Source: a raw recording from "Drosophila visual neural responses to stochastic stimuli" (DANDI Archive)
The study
The authors image neurons of the motion-detection circuit in the optic lobe of living fruit flies by two-photon microscopy during visual stimulation. They alter ion channel expression in single cell types to ask how the timing of excitatory and inhibitory inputs sets the speed tuning of direction-selective T4 and T5 cells.

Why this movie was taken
It is one recording of many, not chosen for its content, from a female with RNAi against the calcium channel cacophony in Tm3, an excitatory medulla input to T4; control flies without the RNAi were also recorded. Tm3 neurons carry the voltage indicator ArcLight, which dims slightly on depolarisation. One grayscale panel shows fluorescence (930 nm excitation). The clip runs 0-59.69 s in 195 frames, about 0.31 s apart, each averaging 4 raw frames (7449-8228 of 8498); times assume 13 Hz, as the file header is inconsistent. Scale, orientation and the stimulus during the clip are not recorded. Stored frames appear motion-corrected, which can leave black margins and jumps; bleaching is uncorrected. Smoothing is 1 px, contrast fixed, gamma 0.8, enlargement 2x. Averaging blurs fast signals, and voltage signals may be too small to see. Horizontal stripes or uniform flicker are probably stray stimulus light.

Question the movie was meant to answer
How does Tm3 membrane voltage vary over time during visual stimulation when cacophony is targeted, and is any change visible in this clip?

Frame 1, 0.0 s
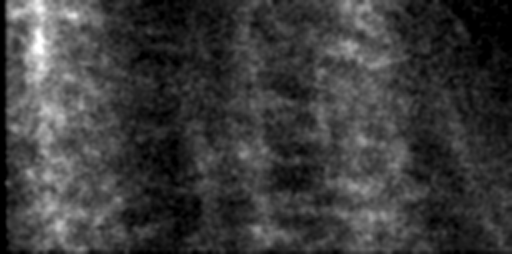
Tm3 neurons repeat across the medulla of the fly's optic lobe, each gathering input from several neighbouring visual columns (PMC4496578), and carry brightness increments inward. In earlier work, light lowers L1's glutamate release; relief from glutamate-gated chloride inhibition, together with GABAergic inhibition elsewhere in the circuit, lets Tm3 depolarise (PMC6845231) and release acetylcholine onto T4 dendrites in layer M10. T4 compares this fast excitation with differently timed excitation and inhibition from neighbouring columns to signal direction. Cacophony is the pore-forming subunit of the main presynaptic calcium channel, so RNAi in Tm3 should weaken calcium entry and release, and may also reshape the voltage response if that current contributes to it. ArcLight in the Tm3 membrane tests this second possibility.

Here the ArcLight-labelled arbors of many Tm3 cells merge into parallel bands separated by dimmer zones, as expected where neurites branch in particular layers and only thin axons cross between them. One band contains a brighter strip, probably densely packed membrane; the middle band is weaker and has a faint, thin companion beside it. The bands are probably medulla layers, but without a recorded orientation I cannot assign them. The neuropil looks intact. Resting voltage cannot be read from one frame, because brightness also reflects expression and membrane density; depolarisation would appear later as slight dimming.

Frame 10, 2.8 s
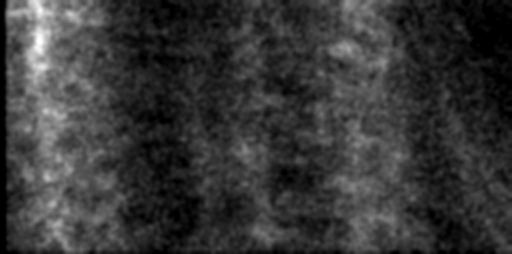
The Tm3 arbors begin to dim together, the direction expected if the population depolarises. Fluorescence holds for the first 1.2 s, then falls unevenly in all three layers, and over the last three frames it is about 8% below its starting level. The layered pattern itself does not move. Neighbouring frames differ by roughly 2-3% within a layer from noise alone, so the shared fall stands out, but from this short stretch I cannot yet say that it lasts.

In other recordings Tm3 depolarises to brightness increments, and ArcLight loses roughly a third of its fluorescence over a 100 mV depolarising step in cultured cells (PMC5584994). A graded response of many cells could therefore dim the layers by several percent. A small shift of the brain in depth could also dim them, and the stimulus at this moment is not recorded. Nothing here separates an effect of cacophony knockdown from Tm3's ordinary response. A small bright spot in the densest band near 1.8 s lasts too briefly to read as local hyperpolarisation.

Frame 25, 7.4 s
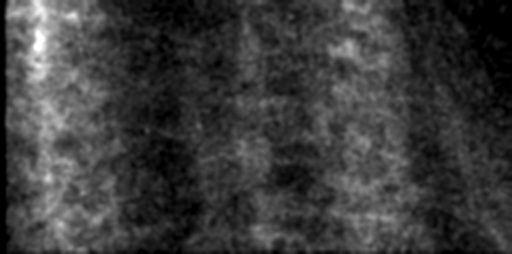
The Tm3 population stays dim for several seconds and then brightens again, which fits a maintained depolarisation followed by repolarisation. All three layers remain about 8-10% below their opening level from 2.8 to 6.8 s, then recover together at 7.1-7.4 s. The dip of the densest strip at 4.9 s belongs to this shared dimming: the middle and far layers are low in the same frame. Bleaching would not reverse like this.

Each Tm3 cell's branches are joined by one neurite, so a change of voltage should reach several layers at once, as happens here. A response that lasts almost 5 s is longer than a brief reaction to one brightness step, so the cells may be seeing a stimulus that keeps driving them, although none is recorded for this clip. Axial movement of the brain remains possible, but the strip keeps its place and shape. Cacophony knockdown could still reduce transmitter release onto T4 while leaving this voltage change intact, which ArcLight in Tm3 would not show.

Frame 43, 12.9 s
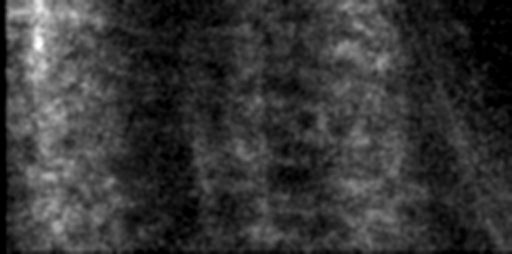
The Tm3 arbors stay bright until 11.7 s and then dim together, repeating the earlier shared fall about 10 s after it began. From 12.0 s the densest strip, the middle layer and the far layer all lose signal, and at 12.9 s each is more than 10% below its bright level. The strip looks thinner only because less of it stands above the surrounding membrane; it is not fading alone.

A dimming shared by connected branches and repeated after a regular pause is what depolarisation locked to a repeating stimulus would produce in ArcLight. Bleaching cannot explain it, because the signal had fully recovered in between. The last frame also carries photon noise, so its full depth should not be taken as voltage. Brain movement repeated with the stimulus remains an alternative, though the fine pattern of membrane shows no clear change. A repeat tells us that Tm3 may still respond despite cacophony knockdown, but not whether the response is normal.

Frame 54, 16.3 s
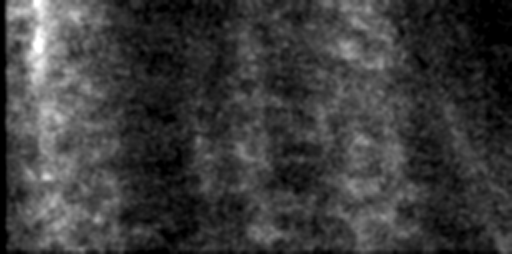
The Tm3 population remains dim until about 15 s and then recovers in every layer, consistent with a second maintained depolarisation that is now ending. At 13.2-13.8 s the layers still lie 8-9% below the clip's average; by 16.3 s the densest strip, the rest of its band and the middle layer are above it, with the far layer rising more slowly. The strip's short swings at 14.2 and 15.1 s are mostly frame noise on top of this shared course.

Because the layers return together, repolarisation through connected branches explains the recovery better than a focus shift confined to one dense sheet. The climb is slower than the fall at 12 s, which could mean that the cells adapt during the stimulus or repolarise gradually; with one frame every 0.3 s and no stimulus record, I cannot choose. Cacophony current might influence such timing, but that needs comparison with control flies.

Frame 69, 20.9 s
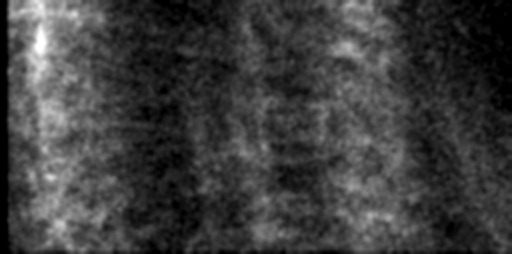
The Tm3 population completes its return to the bright state, the direction of repolarisation for ArcLight, and stays there. After a small dip at 16.6-16.9 s all layers settle 3-5% above the clip's average from about 17.2 s. The far layer gains most, about 10% between 16.3 and 20.9 s. The densest strip varies in outline only within noise. The lack of a lower plateau after two cycles weighs against steady bleaching.

Faint transverse threads cross the dim zone between the middle and far bands, for example at 17.2 and 18.5 s. They run in the direction expected of Tm3 neurites joining one layer's branches to the next, which is the path by which voltage would be shared between layers. Stray stimulus light would add similar brightness to dark and labelled tissue alike, and does not explain changes that scale with the label. Whether cacophony knockdown alters the response would require averaging stimulus-aligned trials and comparing with control flies.

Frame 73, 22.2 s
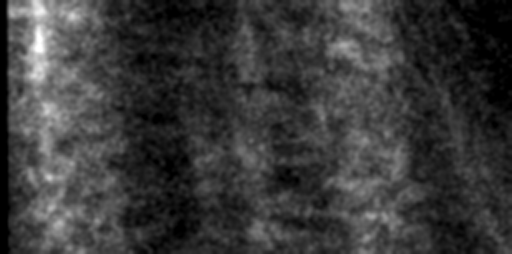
The Tm3 population starts a third shared dimming, again about 10 s after the previous one. All layers are bright at 20.9-21.5 s, weaken by 21.8 s, and by 22.2 s have lost roughly 4-10%, most in the middle and far layers and least in the densest strip. This timing is regular enough to favour a repeating visual stimulus, with Tm3 depolarising in each cycle, over random movement of the brain.

The view also helps with the anatomy. One short transverse thread between the middle and far bands stays in the same place in every frame. Stray stimulus light would be unlikely to return so consistently to one spot, so this thread is more likely a real neurite linking a Tm3 cell's branches in two layers.

Faint oblique fibres also lie beyond the far band. In other work, Tm3 axons leave the inner medulla, cross the second optic chiasm as Tm axons do (PMC6797552), and end in lobula layer 4 (PMC4496578). If these are those axons, the far band would be the inner medulla, where Tm3 contacts T4, but that is only a guess without a recorded orientation.

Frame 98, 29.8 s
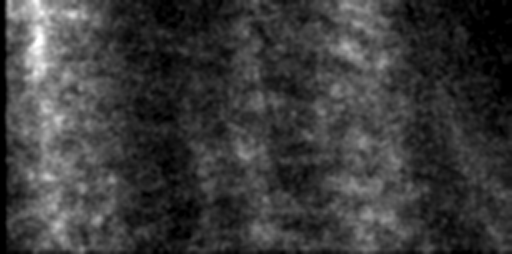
The Tm3 population goes through most of another cycle, dim from 22.5 s and bright again from about 27.4 s. At 22.8-23.7 s the layers lie 4-7% below the clip's average, creep up to about the average by 25 s, slip again at 26.5-26.8 s and then rise together to 2-6% above it. If this is voltage, depolarisation comes on quickly, partly relaxes while the drive continues, and ends after almost 5 s. A round bright spot in the middle layer at 27.4 s is better explained by noise than by local hyperpolarisation.

The oblique fibres beyond the far layer persist, so they are probably real axons. In other work, Tm3 has dendrites in layers M1 and M5 and outputs in M9-M10 (PMC6845231) before its axon continues to the lobula. Three main labelled bands followed by exiting fibres would fit that plan, so the far layer is probably the inner medulla, where Tm3 releases acetylcholine onto T4. Cacophony knockdown should act most directly at those terminals, but any loss of calcium entry or release there is invisible to ArcLight.

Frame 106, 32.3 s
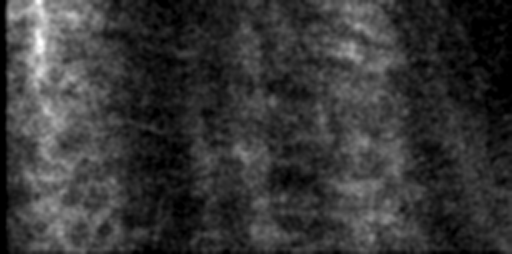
The Tm3 population loses brightness and enters its fourth shared dimming, about 10 s after the third. The layers hover around the clip's average from 29.8 to 31.7 s and by 32.3 s all of them, including the densest strip and the middle and far layers, lie 5-8% below it. The apparent thinning of the strip's continuation is therefore part of a shared dimming, as depolarisation of whole Tm3 cells would cause. The fibres beyond the far layer keep their contrast against their surroundings.

The regular return strengthens the case for a repeating stimulus, although none is recorded. In other recordings Tm3 responds to brightness increments, so alternating light and dark, or periods of patterned stimulation separated by rest, could produce such cycles. If cacophony current helps drive the depolarisation, or helps end it by opening calcium-activated potassium channels, knockdown would probably alter its rise and decay. Frames of 0.3 s show that the fall is quick but not its exact speed.

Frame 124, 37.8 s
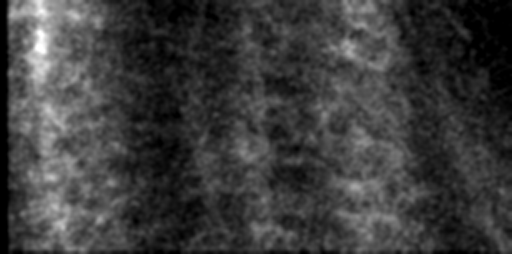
The Tm3 population reaches its dimmest point at 32.6-32.9 s, stays dim until 37.2 s and recovers at 37.5-37.8 s. At the low point every layer is about 10% below the clip's average, and the signal then creeps partly upward before the abrupt return. The quick fall, slow partial recovery and quick return resemble a depolarisation that adapts during a stimulus of about 5 s and ends with it, although the stimulus is not recorded and movement locked to it cannot be ruled out.

The presumed axons beyond the far layer persist, which supports real neurites; their exit to the lobula remains a guess. In the far layer, brighter membrane curves around a dimmer centre. ArcLight lies in the Tm3 membrane, so this could be terminal branches bordering unlabelled neurites of other cells. If these are the outputs onto T4, their dimming with the other layers suggests that voltage reaches them, but says nothing about how much transmitter they release after cacophony knockdown.

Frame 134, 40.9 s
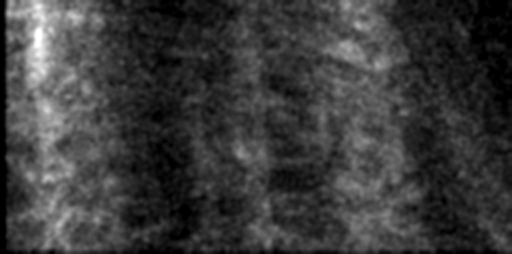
The Tm3 population stays in its bright state from 37.8 to 40.9 s, as expected if the cells rest near their less depolarised level between two responses. The layers remain about 3-7% above the clip's average, without a trend, and the densest strip, middle layer and far layer do not separate from one another. Small differences in the strip's outline are noise.

The curved membrane in the far layer keeps its place and its dimmer centre. Single frames blur or sharpen it, but its contrast varies only as much as noise allows. It is therefore more likely to be terminal branches around unlabelled neurites than a chance pattern. The bright patches along the far layer and the compact one in the middle layer also persist, and are probably clustered Tm3 branches or varicosities. Their persistence reflects membrane density; their brightness, read together with the other layers, is what carries the voltage signal. The effect of cacophony knockdown on that signal remains unresolved.

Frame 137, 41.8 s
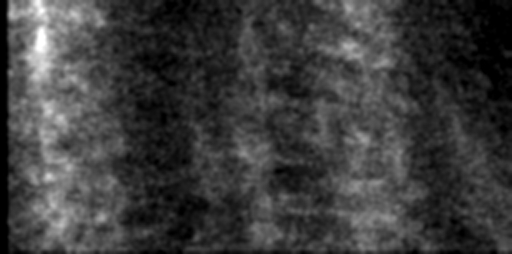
The Tm3 population shows no voltage change I can resolve over this 0.9 s. The densest strip of arbor tightens into a more compact bright core by 41.5-41.8 s while the patches at one end of the far layer soften. A voltage change shared along each cell should move its layers in the same direction, so these opposite changes fit noise or slight tissue movement better. The black margin also widens a little, which suggests that motion correction was following a small shift.

Several parallel transverse threads now bridge the dim zone between the middle and far layers, most distinct at 41.2 and 41.8 s. They are probably Tm3 neurites from neighbouring columns, which would carry depolarisation inward to the presumed outputs onto T4. Their recurrence in similar places weighs against stray light, although I cannot trace one from layer to layer. They show the wiring, not whether cacophony knockdown alters the signal it carries.

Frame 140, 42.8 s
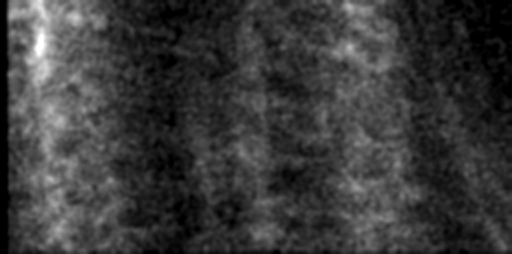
The Tm3 population begins its next shared dimming at the end of this second, about 10.5 s after the previous one. The layers are still bright at 41.8-42.5 s, and at 42.8 s the densest strip, the rest of its band, the middle layer and the far layer are all 5-7% below their 41.8 s level. The strip's weaker continuation looks more even because it dims with the rest. The direction and the spread across layers fit depolarisation of whole Tm3 cells; a single frame alone would be weak evidence, but it falls where the earlier rhythm predicts.

The transverse threads between the middle and far layers vary in sharpness from frame to frame, as thin, faint neurites would near the noise limit, and they stay in the same places. They probably carry this shared voltage change between layers. The oblique fibre beyond the far layer is also present, supporting a real neurite, probably an exiting axon. None of this isolates an effect of cacophony knockdown.

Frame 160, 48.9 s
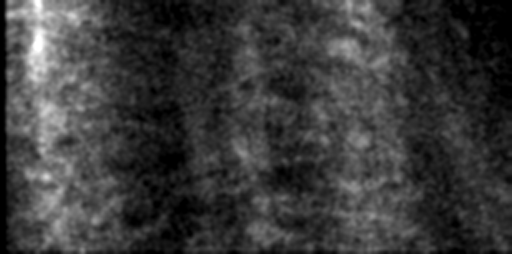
The Tm3 population dims in all layers from 43.1 s and brightens again from 47.7 s, another apparent depolarisation of a little under 5 s. For most of this stretch the layers lie 2-7% below the clip's average; a brief shared rise near 46.5 s is followed by a renewed dip at 47.1-47.4 s before the full recovery. The core of the densest strip changes length mainly because its edges fade and return with this cycle, and the middle and far layers follow the same course. Depolarisation spreading through connected branches explains that better than a focus shift in one layer.

The small dim gap beside the strip is present throughout, in the same place. That steadiness makes it likely that unlabelled processes of other cells pass between Tm3 branches here. Beyond the far layer, a long oblique fibre and a short one also persist, supporting several exiting axons. Neither structure tests how cacophony knockdown affects Tm3 voltage or release.

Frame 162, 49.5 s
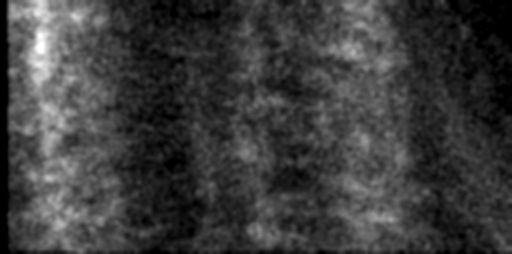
The Tm3 population stays in its bright state over these 0.6 s, with no change shared by the layers beyond frame noise. This fits cells near their less depolarised level between two responses.

The long oblique fibre beyond the far layer looks sharper or fainter from one frame to the next, but its contrast differs no more than noise allows, so it is a steady structure and probably an exiting axon. A small round gap beside the strip is most obvious at 49.2 s; the same spot is darker than its surroundings in earlier frames too, so it probably marks another unlabelled process between Tm3 branches, like the gap lower down. Such structure shows where Tm3 membrane lies, not its voltage, and the effect of cacophony knockdown remains unresolved.

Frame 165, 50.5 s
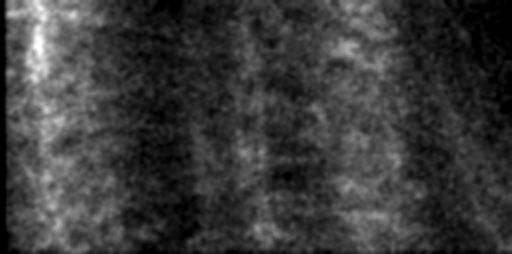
The Tm3 population stays bright over this second, with at most a slight decline of about 3% by 50.5 s that does not exceed frame noise. The thinning of the strip's continuation belongs within that noise, so no new depolarisation has clearly begun.

The two dim gaps beside the strip, a lower one and a rounder one higher up, are both present. Each keeps its position, and changes in sharpness between frames are no larger than photon noise. Unlabelled processes of other cells therefore probably pass between Tm3 branches at both places, as expected where many columnar neurons share a medulla layer.

Beyond the far layer, the long oblique fibre is present with a hint of a parallel neighbour, as in a thin bundle of exiting axons. The effect of cacophony knockdown remains unresolved.

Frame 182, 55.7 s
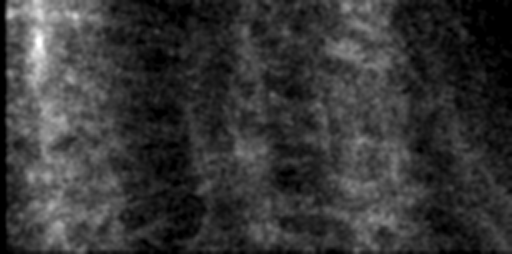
The Tm3 population stays bright until 52.6 s and then dims together for the sixth time, about 10 s after the previous fall. From 52.9 to 55.7 s all layers lie about 2-7% below the clip's average, lowest at 55.7 s, when the densest strip, the middle layer and the far layer are each 7-9% down. The middle layer does follow, so this is a sustained dimming shared by connected branches rather than a single noisy frame. It is in the direction of depolarisation and keeps the rhythm seen before, as a repeating stimulus would produce.

The lower and the rounder gap beside the strip stay in place, which supports unlabelled processes between Tm3 branches. Beyond the far layer, a short separate thread lies apart from the long oblique fibre and is probably another neurite. That Tm3 keeps cycling suggests its light-driven voltage response survives under cacophony RNAi, if the dimming is voltage; how it compares with a normal response is unresolved.

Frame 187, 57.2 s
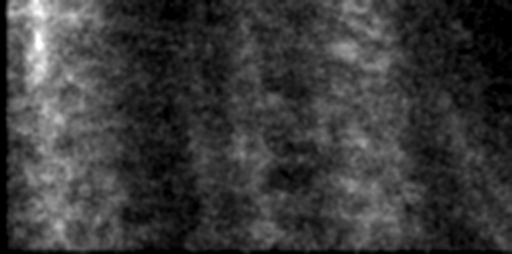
The Tm3 population climbs out of its dim state, the direction of repolarisation. All layers are still low at 56.0 s, partly recover at 56.3 s, slip at 56.6 s and reach about the clip's average by 57.2 s. The middle layer rises by roughly as much as the densest strip and the far layer, as expected if whole Tm3 cells change voltage together. The recovery takes about a second and comes almost 5 s after the fall, so it fits the end of a repeated response.

The gaps beside the strip and the long oblique fibre beyond the far layer keep their positions; their changing sharpness is within noise. A shift in focus large enough to change every layer's brightness might be expected to alter such fine structure, and none is apparent. Whether cacophony knockdown slows or weakens this repolarisation cannot be judged without control flies.

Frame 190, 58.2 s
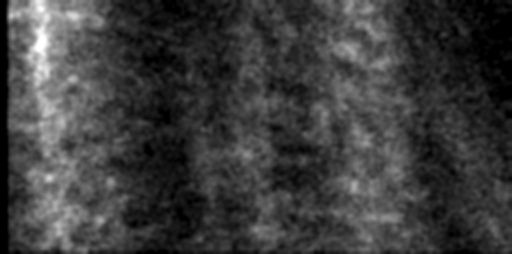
The Tm3 population finishes its return to the bright state. All layers brighten together over this second, by about 5%, and by 58.2 s the densest strip, its surrounding band, the middle layer and the far layer stand equally high, 6-7% above the clip's average. For ArcLight this is the direction of repolarisation, and its spread across layers fits cells whose branches are electrically joined.

The patches at one end of the far layer and the two gaps beside the strip seem to soften and sharpen between frames, but these differences are within photon noise, and the structures stay in place. A thin transverse line in the far layer, distinct only at 58.2 s, lies near a fainter line that recurs there, so it may be a neurite, although stray stimulus light could add to it. Cacophony's effect remains unresolved.

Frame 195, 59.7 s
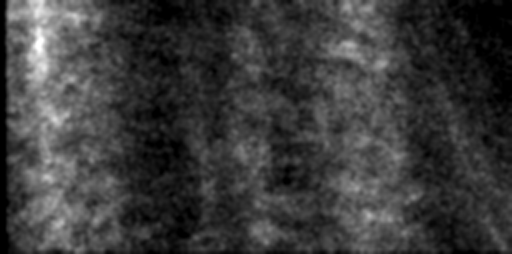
The Tm3 population ends the clip in its bright state. From 58.2 to 59.7 s all layers stay 4-7% above the clip's average, with no new shared dimming.

The two gaps beside the strip, the ring in the far layer and the long oblique fibre are all still in place. Their steadiness supports unlabelled processes between Tm3 branches and a bundle of exiting axons, and shows that the focal plane has hardly changed.

Across the clip, the arbors dim together six times, about every 10 s and for almost 5 s each, by roughly 5% in the densest band and 9-10% in the middle and far layers. Bleaching cannot do this, and a common change in laser power or detector gain should affect equally bright layers alike. Stimulus-locked Tm3 depolarisation is the best explanation, but the stimulus is not recorded, and brain movement or an effect of pH on ArcLight could contribute. Without controls given the same stimulus, cacophony's effect on this response remains unresolved; transmitter release was not measured.

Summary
Tm3 carries brightness increments through the fly's medulla. In earlier work, light reduces L1's glutamate release and Tm3, relieved of glutamatergic inhibition within a wider circuit that also uses GABA (PMC6845231), depolarises and releases acetylcholine onto T4. Cacophony supports calcium entry for that release, so its knockdown should weaken Tm3 output and might also reshape its voltage response.

From 0 to 59.7 s, ArcLight shows Tm3 membrane in three main layers joined by transverse threads, with oblique fibres beyond the far layer. The far layer is probably the inner medulla, where Tm3 contacts T4, but orientation is unrecorded. This anatomy is steady; its brightness is not. All layers dim together at about 2, 12, 22, 32, 43 and 53 s and recover at about 7, 16, 27, 37.5, 48 and 57 s. The dimming averages about 5% in the densest band, 10% in the middle layer and 9% in the far layer, and appears in the layers within one 0.3 s frame. Bleaching is negligible.

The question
A change is visible: a shared dimming of almost 5 s that repeats about every 10 s. It is too regular for drifting noise, and the best explanation is Tm3 depolarising with a repeating stimulus. Equally bright layers dim by different fractions, which argues against a change in laser power or detector gain; stray light should not scale with the label; and the fine membrane pattern is nearly the same in both phases, which argues against a large focus shift. Small stimulus-locked movement in depth remains possible. ArcLight loses about a third of its fluorescence for 100 mV in cultured cells (PMC5584994), so 5-10% would mean a shift of some 15-30 mV if that scale held; this is large for a population average, and the display's black level may inflate the percentage.

The stimulus is not recorded, so light and dark cannot be matched to the phases. A second knockdown fly alternates with the same period, again least in its densest band; a third does not clearly do so. Three control clips show no 10 s cycle, but their recordings differ in length and view, and their stimuli are unknown. No knockdown effect can therefore be inferred. Responses faster than a frame could be missed, and transmitter release was not measured.

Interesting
1. The middle and far layers, and the zone between them, dim about twice as strongly as the densest band. Voltage might spread unevenly, or that band might hold more ArcLight that cannot respond, such as protein inside the cell. I am confident of the difference, not of its cause. Recording both layers with a known light step in control and knockdown flies, beside a voltage-insensitive membrane marker, would test it.

2. Within the dim phase the signal falls quickly and then creeps partly upward. Tm3 may adapt while its drive continues, and calcium current through cacophony could shape this. My confidence is moderate for the shape and low for the cause; stimulus-aligned recording at full frame rate, with controls, could test it.

3. Two gaps beside the densest strip and a dim-centred ring in the far layer persist through the whole clip, as do the oblique fibres. The gaps are probably unlabelled processes of other cells between Tm3 branches, and the fibres probably Tm3 axons heading to the lobula, where knockdown could also affect output. I am fairly sure these are real structures, less sure of their identity; two-colour imaging and a z-stack could settle it.

